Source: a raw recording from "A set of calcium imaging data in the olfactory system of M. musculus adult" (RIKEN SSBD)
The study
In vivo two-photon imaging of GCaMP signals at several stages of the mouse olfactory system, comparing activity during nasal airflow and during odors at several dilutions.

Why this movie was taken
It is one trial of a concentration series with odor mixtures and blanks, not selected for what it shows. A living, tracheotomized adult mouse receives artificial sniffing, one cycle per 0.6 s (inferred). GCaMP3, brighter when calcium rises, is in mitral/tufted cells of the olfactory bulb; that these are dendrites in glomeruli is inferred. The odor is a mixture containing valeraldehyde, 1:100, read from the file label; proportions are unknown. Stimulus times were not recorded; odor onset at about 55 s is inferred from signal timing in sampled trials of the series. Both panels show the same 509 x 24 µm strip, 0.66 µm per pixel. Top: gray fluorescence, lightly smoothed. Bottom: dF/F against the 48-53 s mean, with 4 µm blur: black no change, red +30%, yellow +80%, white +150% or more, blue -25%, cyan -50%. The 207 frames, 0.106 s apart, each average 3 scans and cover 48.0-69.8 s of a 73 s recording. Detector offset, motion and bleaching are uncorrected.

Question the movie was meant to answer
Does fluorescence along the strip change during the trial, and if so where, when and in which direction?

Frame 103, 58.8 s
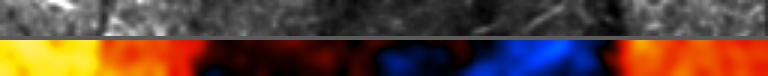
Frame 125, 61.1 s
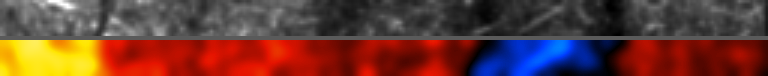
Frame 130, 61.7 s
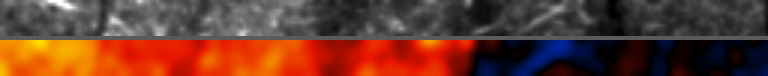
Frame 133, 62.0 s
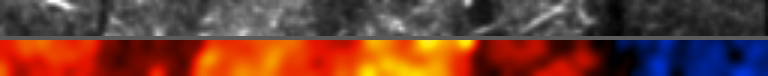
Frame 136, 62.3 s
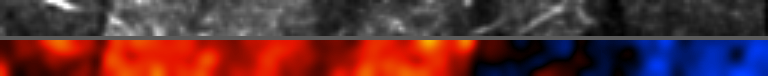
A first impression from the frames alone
Odor splits one shared sniff rhythm into two nearly opposed phase classes that alternate across sharp glomerular borders. Seen: before 55 s all domains rise and fall together at about 0.6 s. From about 57 s the first and second groups peak together, while the end patch and the tufts across the sharp line peak about 0.2-0.3 s later. The alternation is plain in 62.0/62.3/62.6/62.9 s: the first group is low/high/low/high, while the across-line, middle and oblique tufts are high/low/high/low. The same phase is shared by non-adjacent domains, and neighbours oppose each other. Established: glomeruli can have odor-specific latencies within a sniff. Inference: receptor latency differences or alternating lateral inhibition could produce this. The opposition continues after the strong responses begin to collapse near 61 s, so it does not need maximal excitation. A uniform focus shift cannot give opposite signs across a border.

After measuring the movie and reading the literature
Strong odor desynchronizes some neighboring glomeruli
In one mouse given artificial sniffs, tissue patches that normally brighten together with each sniff fell out of step during strong odor, by nearly half a cycle across two of five borders in the main movie, and afterwards one previously excited patch pulsed upside down relative to its own earlier rhythm.

What cannot be tested comes first: the files hold no valve or airflow times, no receptor or inhibition signal, no unaveraged scans and one mouse, so cause is inferred throughout. The probable source paper was not readable.

Before odor, six domains of mitral/tufted dendrites brighten together once per 0.6 s sniff, within about 0.06 cycle. In a blank, no pair parted by more than 0.123 cycle.

During strong odor the rhythm splits. Excited B and F peak slightly early (-0.13, -0.08 cycle) and A, C and D late (+0.37, +0.29, +0.28). Across its two borders B is nearly a mirror image of A and C (r = -0.88 for each), and it agrees with distant F (0.83). That is 2 of 5 borders, 5 of 20 over four odor trials, all at B. The reader's frames at 62.0-62.9 s are exact in raw values. The B-C opposition recurs in Bz100 and, weaker, in Bz300; at 1:2700 C shifts but B does not; the blank shows none. Averaging, detrending, clipping and motion do not produce it: row halves agree, and simulated traces never erred beyond 0.035 cycle.

Two parts of the reading fail. Phases are graded: neighbours C and D agree, E is weak and intermediate. And the opposition does not simply persist: at about 61.5 s C, D and E return to their pre-odor phase while B jumps to +0.46 cycle.

The simplest account is an odor component with its own latency and sign in each glomerulus, added to the airflow rhythm. A is strongly excited yet late. Against it, D and E mainly lose amplitude, and C dips at onset, as inhibition would give. Reciprocal inhibition is weakened by C being delayed at 1:2700 while no domain is excited above baseline in the mean. I give input timing about 0.5.

The nearest opened paper, PMC8059884, reports glomerulus-specific input latencies of about this spread. The source, by its title 'Mechanosensory-based phase coding of odor identity in the olfactory bulb', probably covers the split itself. What remains possibly new is the aftermath: of 8 strongly excited domain-trials, 3 invert against their own pre-odor phase, 4 lose their modulation and 1 is normal; F in Bz100 inverts later. It is a minority outcome in one mouse. Airflow, odor clearance and receptor-axon calcium at offset, at two sniff periods, would separate washout from inhibition.

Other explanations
1. Lateral inhibition between neighbours. For: C, D and E dip as B and F rise; sharp phase borders. Against: C and D are in phase; A is excited and late; C is delayed in Var2700 although no domain there is excited above baseline in the mean at 57-61 s. PMC8059884 reports that MT suppression was nearly always matched by glutamate suppression. About 0.25; untested directly.

2. Inhibited receptor input or loss of airflow drive only. Fits D and E, and the abolished modulation after odor (F Var100 x0.05, B Bz300 x0.04). Does not give the late strong modulation of A (x1.36) or C in Bz100 (x1.63). About 0.2 as the whole account.

3. Focus shift, motion, crosstalk or sniff-rate change. Against: opposite signs across narrow lines, 0-pixel border shift (main movie), flat blank, C, D and E return to their own phase. Below 0.02.

4. Processing. Averaging 3 scans delays all domains equally; the gray panel, not the baseline-normalized one, was measured; clipped pixels are 0.04% white and 0.2% black in the three strong-odor movies. In 500 simulated traces with a normal-phase rhythm on a steep decay and 3-scan averaging, apparent phase error never exceeded 0.035 cycle. Below 0.02.

5. GCaMP3 saturation or kinetics. Excited B and F are early and weakly responding C (+20%) is late, so no simple relation to brightness; not tested separately. Below 0.05.

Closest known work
Nearest opened: PMC8059884 (passages read). Same: glomerulus- and odor-specific inhalation-linked latencies and suppression on MT dendrites. Differs: the passages read do not show a shared clean-air rhythm splitting, or inversion after odor. Left as new relative to it: the near half-cycle split of neighbours and the post-odor inversion.

Iwata et al. 2017 (no PMC id found, not opened): by title, probably the same phenomenon and data.

PMC6597857 (passages read): MTC latency diversity exceeds that of input; few suppressive inhalation responses (9% of MC, 2% of sTC pairs). Differs: 0.25 Hz inhalation, single cells.

PMC7378796 (passages read): sniff-locking in GCaMP6f and odor-evoked phase advance in putative mitral cells; resembles the advance in B and F, not a comparison of neighbouring glomeruli.

PMC12236928 (passages read): MTCs of late-activated glomeruli often inhibited early during odor; awake, natural sniffing.

PMC3610170 (passages read): MTC glomerular signals modelled as summed sniff transients; the passages returned show no antiphase or inversion.

PMC4267717 (passages read): behavioral discrimination of glomerular timing; no sniff-phase split shown in the passages.

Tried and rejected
Rejected as causes: lateral motion (0-pixel border shift, main movie), duplicate frames (0 in 5 movies), clipping, sniff-rate drift (blank phase within about 0.02 cycle over 40 s), detrending and 3-scan averaging (500 simulations, maximum 0.035 cycle), spontaneous desynchrony (blank maximum 0.123 cycle).

Rejected as readings: strict neighbour alternation (2 of 5 borders), two discrete classes, one opposition lasting through offset, inversion as the general aftermath (3 of 8).

Unreliable fits not used: E in Var100 and D in Var2700 and Bz300 during odor, A in Bz300 during odor, F in Bz100 at 57-66 s, A after odor in Var100 and Bz100 (row halves disagree).

Cannot be tested here: unaveraged scans, other animals, valve and flow timing, mechanism.

